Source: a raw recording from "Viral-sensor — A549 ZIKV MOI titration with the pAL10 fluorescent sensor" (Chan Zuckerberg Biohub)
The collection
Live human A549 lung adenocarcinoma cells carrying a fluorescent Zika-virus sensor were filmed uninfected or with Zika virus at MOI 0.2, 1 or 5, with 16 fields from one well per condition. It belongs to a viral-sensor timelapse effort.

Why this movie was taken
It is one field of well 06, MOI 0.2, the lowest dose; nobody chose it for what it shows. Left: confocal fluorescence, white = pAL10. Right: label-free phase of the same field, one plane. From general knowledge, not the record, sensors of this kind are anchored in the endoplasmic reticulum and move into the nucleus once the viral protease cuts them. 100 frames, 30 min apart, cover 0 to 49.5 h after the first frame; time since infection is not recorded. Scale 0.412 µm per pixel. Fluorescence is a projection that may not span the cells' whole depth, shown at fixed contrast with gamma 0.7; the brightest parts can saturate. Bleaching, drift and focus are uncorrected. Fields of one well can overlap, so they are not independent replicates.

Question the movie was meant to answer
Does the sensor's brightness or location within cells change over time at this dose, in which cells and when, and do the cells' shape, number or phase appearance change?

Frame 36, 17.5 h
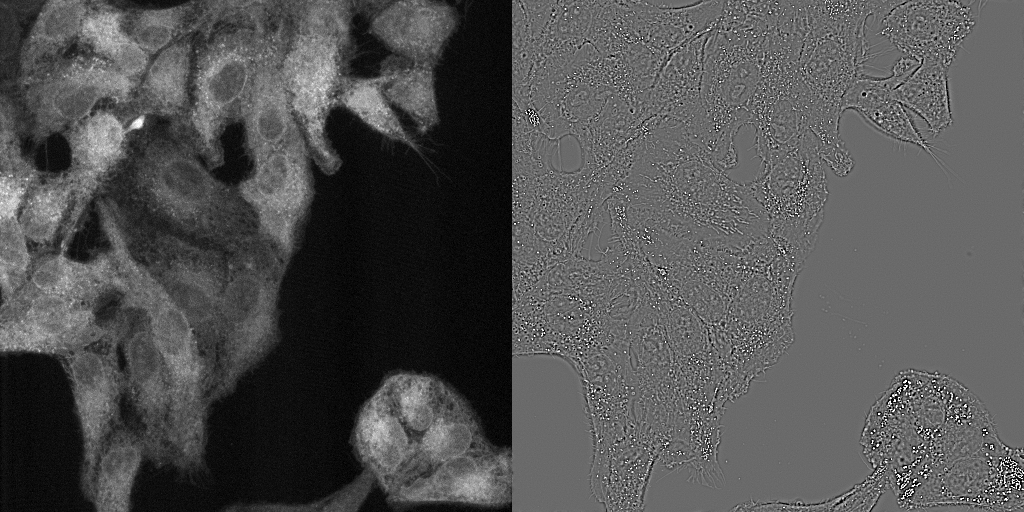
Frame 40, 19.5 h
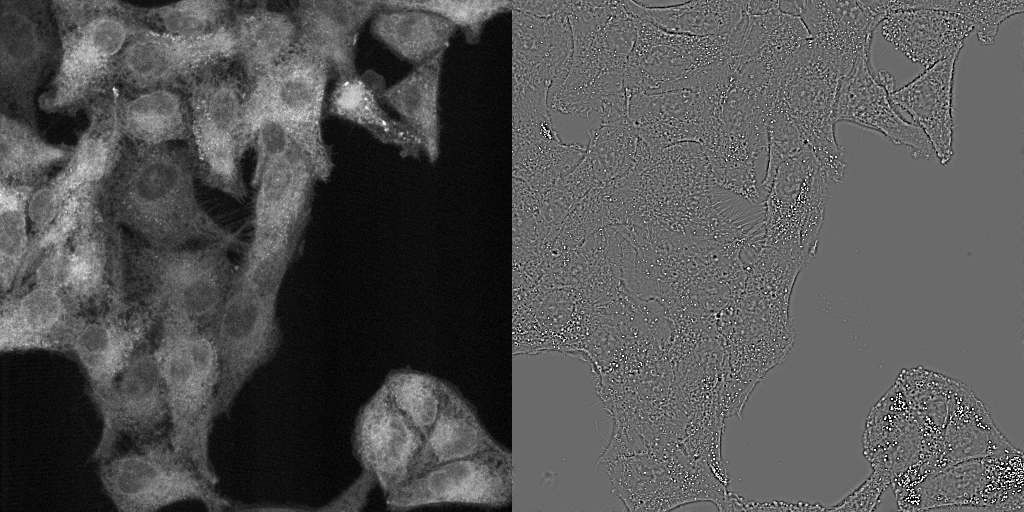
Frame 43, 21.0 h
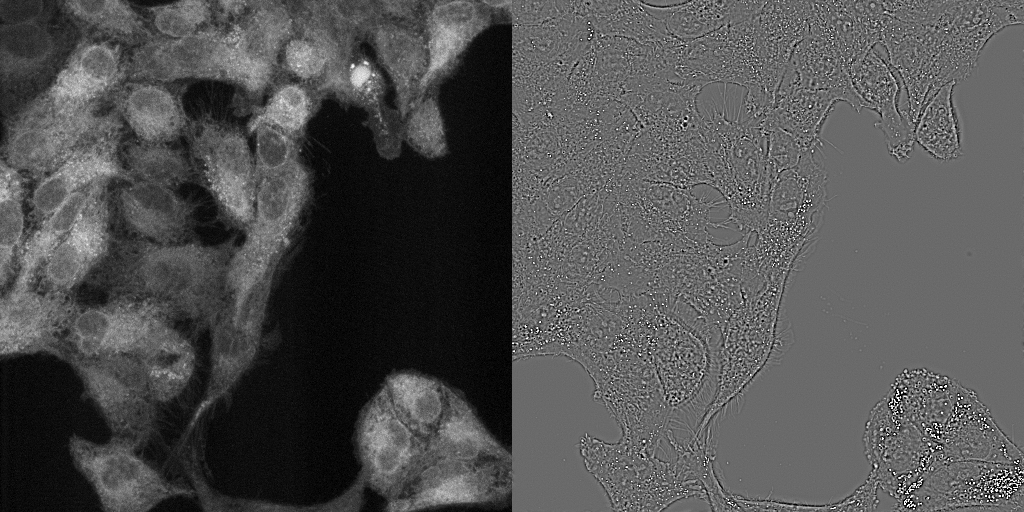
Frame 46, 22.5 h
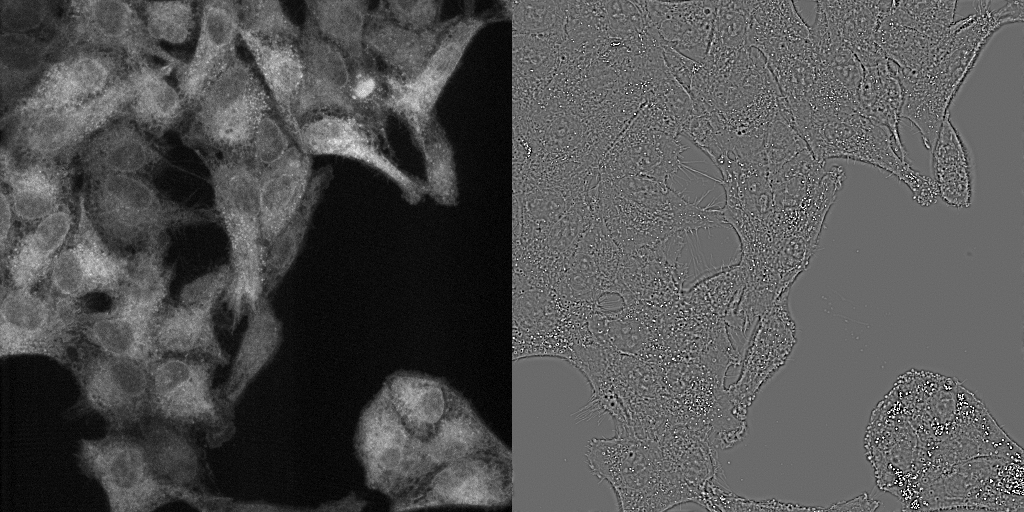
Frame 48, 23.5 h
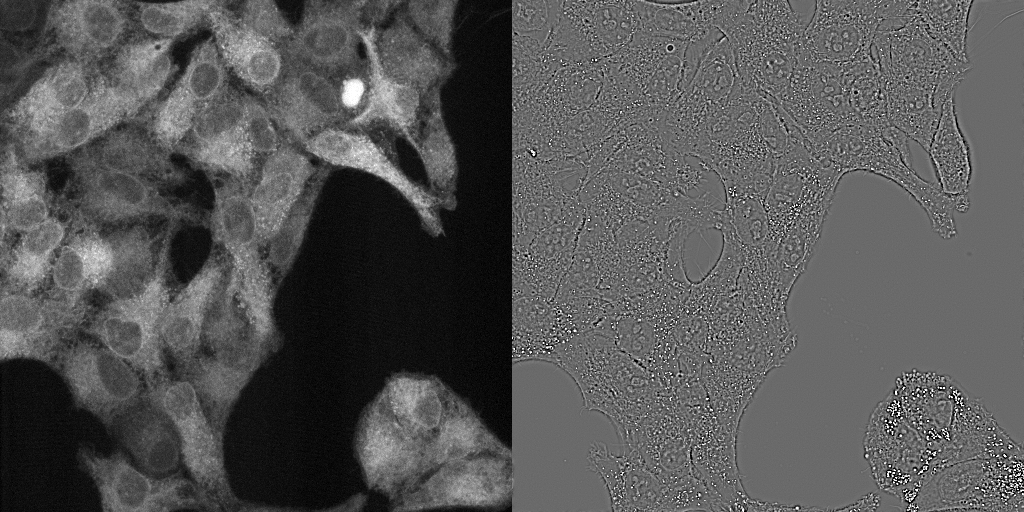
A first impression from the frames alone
One cell moves its sensor from ER to nucleus, keeps it there about eight hours, then vanishes. Seen: at 17.5-18 h pAL10 becomes a smooth, nucleus-sized pool with no darker interior. By 21 h the cytoplasm is nearly empty, the nucleus stays bright to about 26 h, and it is gone at 26.5 h. Knowledge: release of reporter from the ER by viral protease predicts this. Inference: this is the field's only detectable infection, and it probably ended in death. The sequence gives single-cell timing of protease onset, cytoplasmic emptying and loss.

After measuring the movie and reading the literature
A Zika sensor enters one nucleus, then vanishes
In one cell of a low-dose Zika culture the virus sensor collects in the nucleus, the bright nucleus gets smaller, and about eight and a half hours later its light disappears, which fits infection and death but was not tested by any stain; a published Zika sensor study in the same cell line already timed this sequence.

What could not be tested comes first. There is no viral stain, protease control, DNA dye, death marker or raw z-stack, so infection and death are inferred.

What is seen concerns one cell. The uncut sensor marks the endoplasmic reticulum, and four of four reference cells here have nucleus-to-cytoplasm ratios of 0.76-0.96. This cell stands at about 1.7 at 17.5 h and 6.8 at 19 h, while its outer cytoplasm drops about threefold by 21 h. Onset is 17.5 h or earlier. The first reader described a stable pool; in fact the filled body shrinks, from about 149 to 56 µm² by 21 h and about 45 by 22.5 h. I read that as condensation. The summed signal of the body falls over the same hours, so simple transfer of sensor into the nucleus is not shown quantitatively.

The body is gone at 26.5 h, leaving a dark gap in the neighbouring cell. The projection could have helped: its late flicker follows the field's phase contrast, so focus or depth sampling affects it, and the loss falls in a low-contrast frame. But contrast recovers in the next frame and the body does not. Lifting out of the imaged depth remains possible. Excerpting is not an issue, since every frame was available; saturation clips late brightness.

Infection is the best reading. Lasting filled nuclei occur in three of three other infected movies and none of two uninfected ones; rounded control cells look filled only briefly. The limits are one uninfected well, overlapping fields, and a detector that missed several frames of this very cell. The main field has no other lasting filled nucleus that this detector or the sheets show; weaker infections cannot be excluded.

Death is probable, not shown. In field 002002, two of two inspected losses came with a corpse in place in phase. Here none of one did: debris appeared 2.5 h later, about 40 pixels away. Lysis, extrusion and engulfment cannot be told apart.

Neither the strong shrinkage nor the 8.5 h interval can be generalised. Of nine long tracks elsewhere, eight shrank by 3-31% and one grew, over about 11-30 h.

The sequence is known. McFadden and colleagues plotted time from nuclear translocation to death with a Zika-cleaved reporter in A549 cells, over half dying within 16 h (PMC5850402). ER-anchored reporters have been filmed in dengue infection (PMC9640912; PMC12336820). What remains is one further example at low dose.

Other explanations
1. The body lifted out of the projected depth at 26.5 h. For: its flicker in f48-53 follows the field's phase contrast, and the loss frame is a low-contrast one. Against: still absent at f55 when contrast recovers, and never seen again. About 30% as the immediate cause; compatible with extrusion of a dying cell.

2. Engulfment by the neighbour. For: the body sits in the neighbour's concavity and leaves a round hole. Against: nothing separates inside from above in one projection. About 15%; compatible with death.

3. Death or rounding without infection, sensor trapped in a dense body. For: rounded control cells look filled for a frame or two; summed nuclear signal fell rather than rose. Against: the nucleus fills and the cytoplasm empties while the cell is spread; 0 of 2 control movies have even a three-detection track. About 8%.

4. Bleaching or display artefact for the filling itself. Against: neighbours keep dark nuclei in the same frames. Under 2%.

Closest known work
Nearest: PMC5850402 (McFadden 2018; opened at keyword passages). A549 cells with a Zika protease-cleaved NLS-GFP reporter, filmed every 10 min. It plots time from nuclear translocation to death: more than 50% dead within 16 h, about 80% by 40 h, under 10% of uninfected cells. The caption of its Figure 5 describes sequential GFP and DIC images of single cells to death. Same: cell line, virus, principle, translocation then death, single-cell timing. Differs: another reporter construct, MOI 10, death called in DIC; the passages read do not describe nuclear shrinkage. Left as new: nothing established, only one more example at MOI 0.2.

PMC9640912 (FlavER; opened at passages): ER-anchored NLS reporter; translocation from about 8 h in dengue-infected U2OS cells, none in mock. Differs: dengue live imaging, 20 h.

PMC12336820 (FlavER follow-up; opened at passages): nuclear signal rising over 20 h of dengue infection. Differs: cleavage-site kinetics.

PMC7349056 (opened at passages): wild-type A549 confluency was not affected by Zika at MOI 0.1 over six days, while RIG-I knockouts died. A bulk measure that speaks mildly against frequent death at low dose; it does not exclude death of one cell.

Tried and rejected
Automatic peak-centred nucleus/ring ratio: rejected before 17.5 h and after 26 h because it locks on to the whole rounded cell or the neighbour.

Single-frame detector counts: not evidence; each control movie gives 8 scattered hits, the inspected ones on rounded cells just after division. Brief hits at the lower right of the main field also follow a division.

Earlier statement that no focus change matched the f48/f51 brightening: withdrawn. The fluorescence sharpness measure shows no clear match, but phase contrast does.

Linking the 29 h phase debris to this cell: not established.

